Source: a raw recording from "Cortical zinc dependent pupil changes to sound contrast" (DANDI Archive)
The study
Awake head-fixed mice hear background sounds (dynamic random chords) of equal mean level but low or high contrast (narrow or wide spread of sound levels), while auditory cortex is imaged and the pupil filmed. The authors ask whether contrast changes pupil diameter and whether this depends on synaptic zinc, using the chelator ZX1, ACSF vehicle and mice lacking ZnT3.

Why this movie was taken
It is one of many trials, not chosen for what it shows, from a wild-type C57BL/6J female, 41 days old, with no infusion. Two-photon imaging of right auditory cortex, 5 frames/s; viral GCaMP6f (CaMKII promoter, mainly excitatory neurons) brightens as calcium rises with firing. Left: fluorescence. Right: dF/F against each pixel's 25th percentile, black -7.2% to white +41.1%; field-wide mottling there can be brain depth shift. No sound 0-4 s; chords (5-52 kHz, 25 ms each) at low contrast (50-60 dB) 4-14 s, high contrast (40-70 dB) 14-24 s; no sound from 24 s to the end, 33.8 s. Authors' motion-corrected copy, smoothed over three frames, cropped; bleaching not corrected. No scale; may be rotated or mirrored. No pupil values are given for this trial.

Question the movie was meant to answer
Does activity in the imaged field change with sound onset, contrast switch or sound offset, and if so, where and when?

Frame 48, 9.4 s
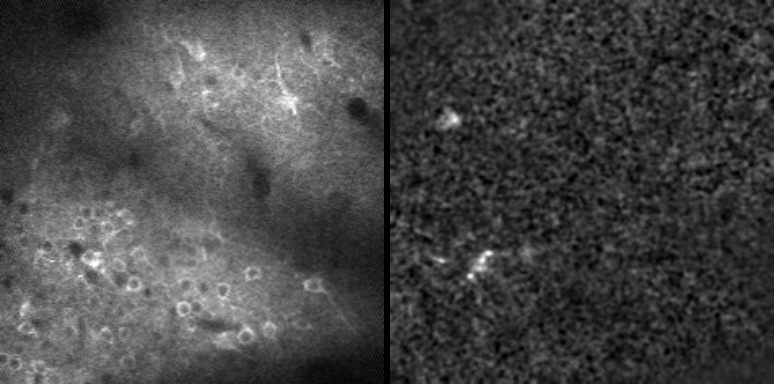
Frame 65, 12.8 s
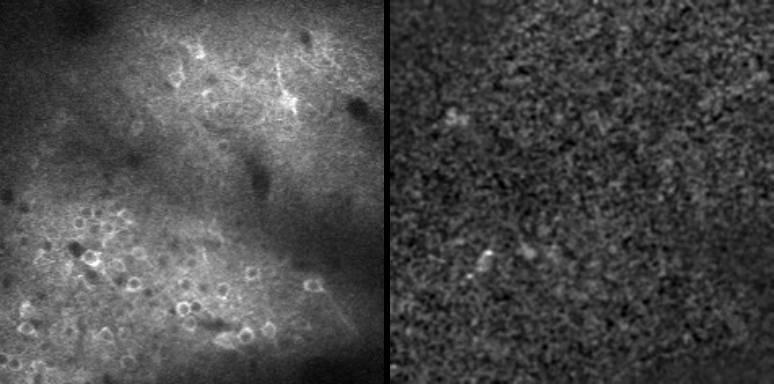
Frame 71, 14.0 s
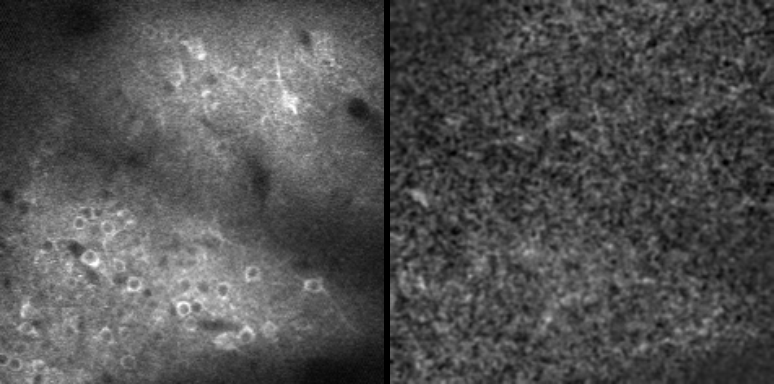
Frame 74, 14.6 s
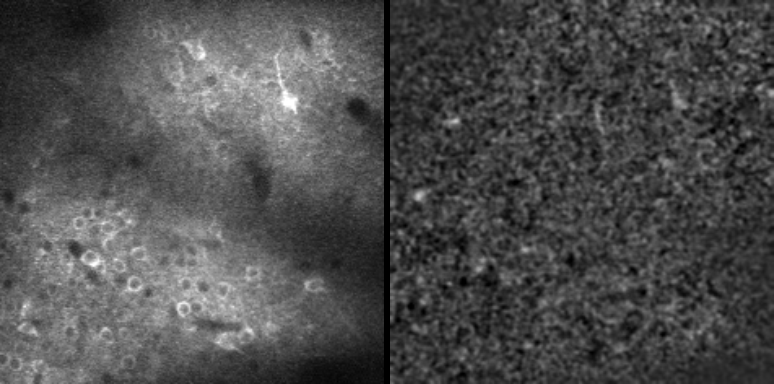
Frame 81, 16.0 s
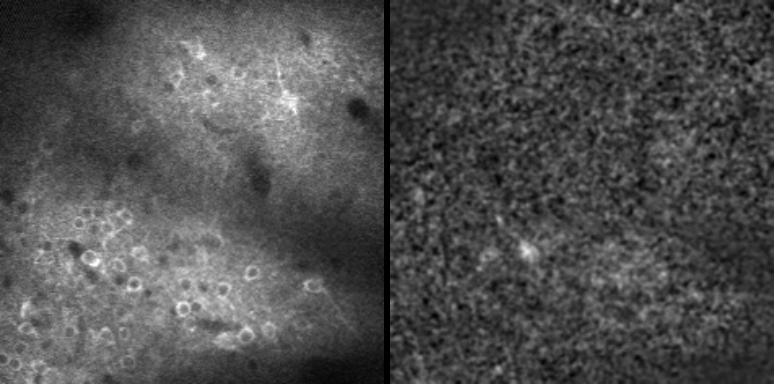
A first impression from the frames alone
One neuron is active only during sound, scales up with contrast and sits out the offset event. Frames: the soma is invisible in the first silence, weakly raised (10-20%) from about 5.6 s in low contrast, climbs from about 0.8 s after the switch to about 50% at 16.6-17.6 s, then falls by 21.2 s. It shows no comparable signal when other cells burst at 24.0-24.4 s, or in the last silence. The notes follow it piecewise but do not join these points. Inference: it could be a slow integrator of spectro-temporal variance, with a slow decline like adaptation, and not a transition detector. The delay of about a second is long for a direct sensory response, so arousal or chance bursting could explain it, and depth shifts change its visible size.

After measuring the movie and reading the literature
A brain cell brightens during background sound
In one trial, one mouse auditory-cortex cell glowed weakly during low-contrast sound and more strongly for some seconds after the contrast rose, but it faded before the sound ended, and no repeat trial exists here to rule out chance or a change in the animal's state.

The needed tests - repeat trials of this field, the reversed contrast order and pupil size - cannot be run, and two tests that could be run went against the contrast claim. The first is steady state: in the last 5 s of each block the cell averages 10.2% in low and 9.1% in high contrast. The second is repetition: 0 of 550 active sites in five other mice are raised in both sound blocks with high at least 1.5 times low.

What is seen is 1 of 41 active sites in one trial. A faint ring-shaped neuron averages 1.6% in the first silence, 8.5% in low contrast, 15.1% in high contrast and -1.1% in the last silence. That order holds for nine combinations of cell size and neuropil correction. The whole soma and parts of its processes fill at 16-18.4 s, so calcium is likelier than focus.

The cell starts 1.2-1.6 s after sound onset, steps up at 12.6 s before the switch, dips, then bursts at about 15.2, 16.5, 17.6 and 20.6 s. It drops below detection after 21.4 s, 2.6 s before the sound ends. A slow integrator of variance should not do this. A passing increase after the switch remains possible: the first 5 s average 21.2% in high and 6.9% in low contrast.

Silence at sound offset is weak evidence, because the image is disturbed from about 1 s before offset, to a similarity of 0.90.

Depth and state stay open. Image components computed without the soma, with similarity and neuropil, explain 84% of its trace, above a null of 77%; fast bumps correlate with one component at r=0.51; no silent frames match the sound frames in depth. Four neighbouring rings show no matching rise, but the bright ring and beaded structure did rise during both sounds.

The field as a whole does relate to the sound block: 8 of 41 sites are raised in both contrasts. Shifting all traces together reaches 8 only within 0.6 s of the true timing, 5 of 170 shifts. This could be sound or a state change that accompanies it. For this cell alone, 7% of shifts fit as well.

One other mouse shows clear sustained sound-locked sites without contrast scaling, although their number does not exceed chance there. Combined onset, sustained and offset responses are already described, contrast gain changes in 0.1-0.2 s, and A1 baseline rate falls slightly in high contrast. The source paper could not be read.

Verdict: a real single-cell signal, partly as described; cause untested, contrast scaling and integration not supported.

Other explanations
1. State, movement or chance bursts (about 40%). For: gaps between bursts, latency, decay before offset; fast bumps correlate with a field-wide component (r=0.51) and a tiny x-shift (r=0.39). Against: confinement to the sound block; joint-shift result. Pupil is missing, so untested.
2. Depth shift as main cause (about 10%; likely contributor). For: four image components with the soma masked, image similarity and neuropil explain 84% of the trace, beyond a time-reversed, shifted null (median 67%, 95th percentile 77%, none of 170 as high); the field is 3.5% brighter in high contrast. Sound frames have no depth-matched silence frames (distance 2476 against 454), so this cannot be fully excluded. Against: four nearby rings (ring80, ring95, ringTop, ringTop2) show no matching rise, though the bright ring/beaded structure 45 px away did rise (7.9% low, 6.9% high) without the high-contrast increase; the late high block is the most displaced on component 1 but the soma is at 3.5%. The components may contain real activity.
3. Slow integrator of spectro-temporal variance (about 4%). Against: baseline return while variance is unchanged, no steady difference, step before the switch, bursts and not a ramp.
4. Passing response to contrast increase on top of sustained drive (about 20%, inside the 50%). For: bursts within 0.8-1 s of the switch; first 5 s 21.2% against 6.9%. Against: one trial, one order; 0 of 550 sites elsewhere.

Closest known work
Nearest: PMC13725235 (passages opened), awake mouse: sustained, onset and offset responses are common and often combined. Same: sustained activity during sound. Differs: averages over repeats, no contrast switch; here one trial. Left as new: only the seconds-long, passing rise after a contrast increase in one cell, unproven.
PMC10412650 (passages opened): low/high switching chords in awake mice, gain dynamics after the switch; no slow single-cell calcium case in the passages read.
PMC3133688 (passages opened): ferret gain adaptation at 86 and 157 ms; cites mean-rate dependence on contrast. Differs: sub-second, gain.
PMC6965083 (passages opened): A1 baseline rate (model offset) falls 8.8% in high contrast; opposite sign to the claim, but a population median and a different measure.
PMC6230796 (passages opened): gain reduced in high contrast in 159 of 160 multiunits.
PMC9295830: tried, not available.

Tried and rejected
Neuropil as the whole source: rejected, the signal survives coefficient 1.0, but raw high-contrast size shrinks (18.4% to 13.8% at 8 px). In-plane drift: at most 0.1 px. Saturation: 0.005% of pixels. Bleaching: cannot give a mid-trial rise and fall (inference).
Processing: the clip is one plane, the whole trial, with no projection or trial averaging or excerpt. The 1-2-1 smoothing blurs timing by about 0.2 s and cannot make a 16 s signal. The change panel's 25th-percentile baseline can alter the apparent size, so traces were taken from the fluorescence panel (gamma undone; 8-bit, so approximate). Authors' motion correction does not correct depth, so depth is the one processing-related source left open.
Depth regression as a correction: rejected as over-fitting. Other-movie traces in a check used swapped x and y; redone in a check. Positive control: the site search finds the obvious onset cell (64,120) and sustained responders in rec_16124261.

